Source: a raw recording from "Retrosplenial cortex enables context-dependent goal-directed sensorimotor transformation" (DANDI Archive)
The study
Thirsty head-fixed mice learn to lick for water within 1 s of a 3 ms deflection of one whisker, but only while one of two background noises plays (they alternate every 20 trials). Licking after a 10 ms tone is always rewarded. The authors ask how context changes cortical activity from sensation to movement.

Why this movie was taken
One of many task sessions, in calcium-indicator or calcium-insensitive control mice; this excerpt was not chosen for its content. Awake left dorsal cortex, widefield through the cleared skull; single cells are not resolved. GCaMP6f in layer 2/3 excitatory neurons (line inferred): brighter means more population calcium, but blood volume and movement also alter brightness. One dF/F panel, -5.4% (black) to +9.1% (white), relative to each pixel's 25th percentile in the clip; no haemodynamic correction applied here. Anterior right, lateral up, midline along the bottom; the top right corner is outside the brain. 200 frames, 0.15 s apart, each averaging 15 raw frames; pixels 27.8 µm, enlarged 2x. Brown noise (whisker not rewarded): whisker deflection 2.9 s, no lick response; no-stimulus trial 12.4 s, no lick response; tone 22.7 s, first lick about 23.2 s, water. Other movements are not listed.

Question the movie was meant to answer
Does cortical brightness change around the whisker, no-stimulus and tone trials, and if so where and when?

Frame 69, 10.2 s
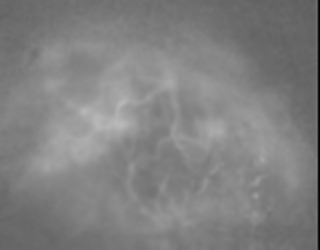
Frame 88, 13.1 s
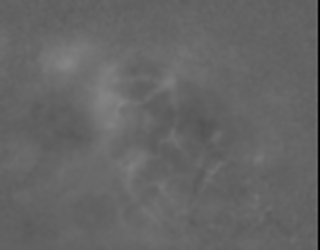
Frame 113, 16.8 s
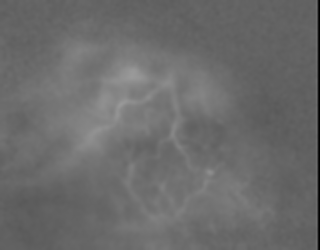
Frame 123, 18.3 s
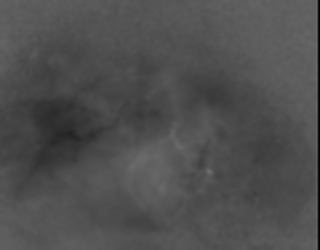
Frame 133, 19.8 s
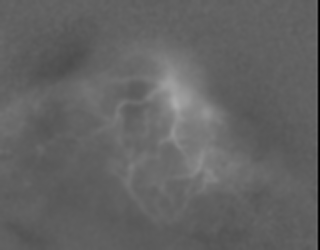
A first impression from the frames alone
A ring of activity surrounds a dark centre whose vessels are not dark. Seen: tissue is dark at 14.4 s, after the brief 14.0 s burst, and at 15.3 s posterior, lateral, frontal and medial cortex brighten around it. Thin vessels in this dark centre are still faintly brighter than the tissue, unlike at 2.1 or 23.7 s when vessels are darker than it. The tissue darkening at 7.8-8.4 s looks similar. Inference: the centre could be in post-burst suppression or refractoriness while activity recruits the rest, or blood could fill parenchymal vessels with little pial dilation. The notes favour hyperaemia, but vessel polarity makes pial dilation alone a weak explanation. Normalising each pixel to its own low percentile could keep vessels looking bright.

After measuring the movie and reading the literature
Dark cortical patch inside a ring of activity
Once in a 30-second recording, a patch of mouse sensorimotor cortex went dark after a brief spontaneous burst and a bright ring then appeared around it; the patch was brightening too, and its pale vessels mostly come from how the picture was scaled.

First, what could not be tested: blood was not measured separately, no units were recorded, and body movement is not listed. The cause of the dark patch is therefore open, and there is one clear event in one movie.

The ring is real. At 13.95 s a spontaneous burst fills mid-hemisphere sensorimotor cortex. Within half a second that tissue falls below its baseline, and at 15.15-15.75 s cortex around it is bright. Patch-minus-surround reaches -1.32 % and does not depend on the baseline chosen. Similar core deficits occur at frames 12-13 and 156, and larger vessel-regressed ones at 110-111, so its depth is not special.

Two parts of the first reading fail. The pale vessels are mainly a scaling effect: the strong vessel darkening at 23-27 s lowers those pixels' own 25th percentile. With 4-21 s as reference, vessels in the patch are slightly darker than tissue, while the obvious vessel darkening at 2.1 and 23.7 s remains. Even in native scale, vessel contrast fell from +0.68 at the burst to -0.18. Vessel polarity is no argument against blood.

Nor is the centre left out. From frame 101 to 104 its core rises 1.73 % and the ring 1.63 %; it lags from 102 to 103, and over 99 to 103 it rises 1.48 against 2.04. Light scattered from the ring may add to this, so recruitment of the centre is not proved.

The fall is much faster than changes in the single GFP clip, which favours calcium decay. The rise is not: core 1.74 % in 0.3 s against a GFP maximum of 1.64. A slower dark centre with dark vessels appears in GFP. I favour a mixture (55%) over dominant suppression (20%) or dominant hyperaemia (20%).

Local bursts do not generally leave local suppression: the mean residual afterwards is -0.01 in this movie, and only RD039b shows a dip, matched by sign-flipped events. Template matching finds no strong repeat in 5 other movies.

Projection and processing matter: 15-frame averaging, optical scatter and per-clip percentile scaling can blur edges and set vessel polarity, but not create the baseline-independent deficit; the excerpt holds one example. The passages read of the source paper do not report it. The nearest opened paper is PMC8285666, evoked orofacial suppression backed by spikes; haemodynamic darkening is also known (PMC5003860; PMC12119086). What remains new is a single ambiguous spontaneous example.

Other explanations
1. Post-burst neuronal suppression or refractoriness dominates (about 20%). FOR: fast fall; a deficit survives the rough vessel regression; in RD039b, the same mouse, the mean local residual 0.75-1.35 s after local peaks is -0.32 v -0.11 before. AGAINST: in the main movie it is -0.01 (331 local peaks); RD057 -0.04 (405), RD042 -0.14 (228), RD049 -0.09 (555), GFP -0.08 (95); only 44-57% of events per calcium movie fall below their pre-event level; sign-flipped events in RD039b give similar negative values (-0.44 before, -0.28 after), so its dip may be a trace property. Blocks within one event are not independent. The centre also rises.
2. Local hyperaemia dominates (about 20%). FOR: timing of about 0.75-1.4 s after the peak; a dark centre exists in GFP; vessels dim more than tissue; rise speed is not clearly beyond GFP. AGAINST: the fall is much faster than GFP; vessel contrast recovers by f103 while the deficit persists, although pial vessels need not report capillary volume.
3. Motion, focus or display creates the whole hole (about 5%). AGAINST: flat outside region, baseline-independent deficit. Motion itself was not measurable.
Vessel polarity as an argument against pial dilation is rejected: it is a baseline effect.
Active orofacial suppression as in PMC8285666 belongs to rival 1; no whisker or tone event occurs at this time, and movement is unlisted.

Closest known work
NEAREST, opened by passages: PMC8285666, Esmaeili et al. 2021, overlapping author group. Same: dark sensorimotor patch beside active cortex in widefield. Differs: whisker-evoked in trained hit trials, about 170 ms, supported by tjM1 spiking. Left as new here: only one spontaneous, unvalidated example after a burst.
PMC5003860, opened by passages: hyperaemia darkens cortex and cross-talks into fluorescence; darker vessels in ratio images mean dilation. Same optical issue; no spontaneous ring seen in those passages.
PMC12119086, opened by passages: GFP signals from haemodynamic occlusion, spatially heterogeneous. Differs: averaged behavioural and visual events.
PMC11002944, opened by passages: GCaMP depression after activation, with oxyhaemoglobin still raised. Differs: microstimulation or visual stimulation, separate blood measurement.
PMC10991327, opened by passages: standing and travelling waves in spontaneous calcium activity; broad class only.
PMC5604087, opened by passages: epileptiform events in some GCaMP lines; not shown to apply here.
PMC10592480, abstract only: joint neural and haemodynamic mapping in awake mice.

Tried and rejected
Baseline dependence of vessels: accounts for most of their brightness. Burst map predicting dark map: no better than other times. Event-triggered local undershoot in six movies: absent in the main movie, present only in RD039b, where sign-flipped events look similar. Ring-template search: no strong repeat. Rise speed as a blood-versus-calcium test: inconclusive, core 1.74 v GFP 1.64. Vessel mask transfer to RD039b failed (registration r 0.13), so those numbers are not used. Lagged model of vessel contrast fitted poorly (R2 0.40).

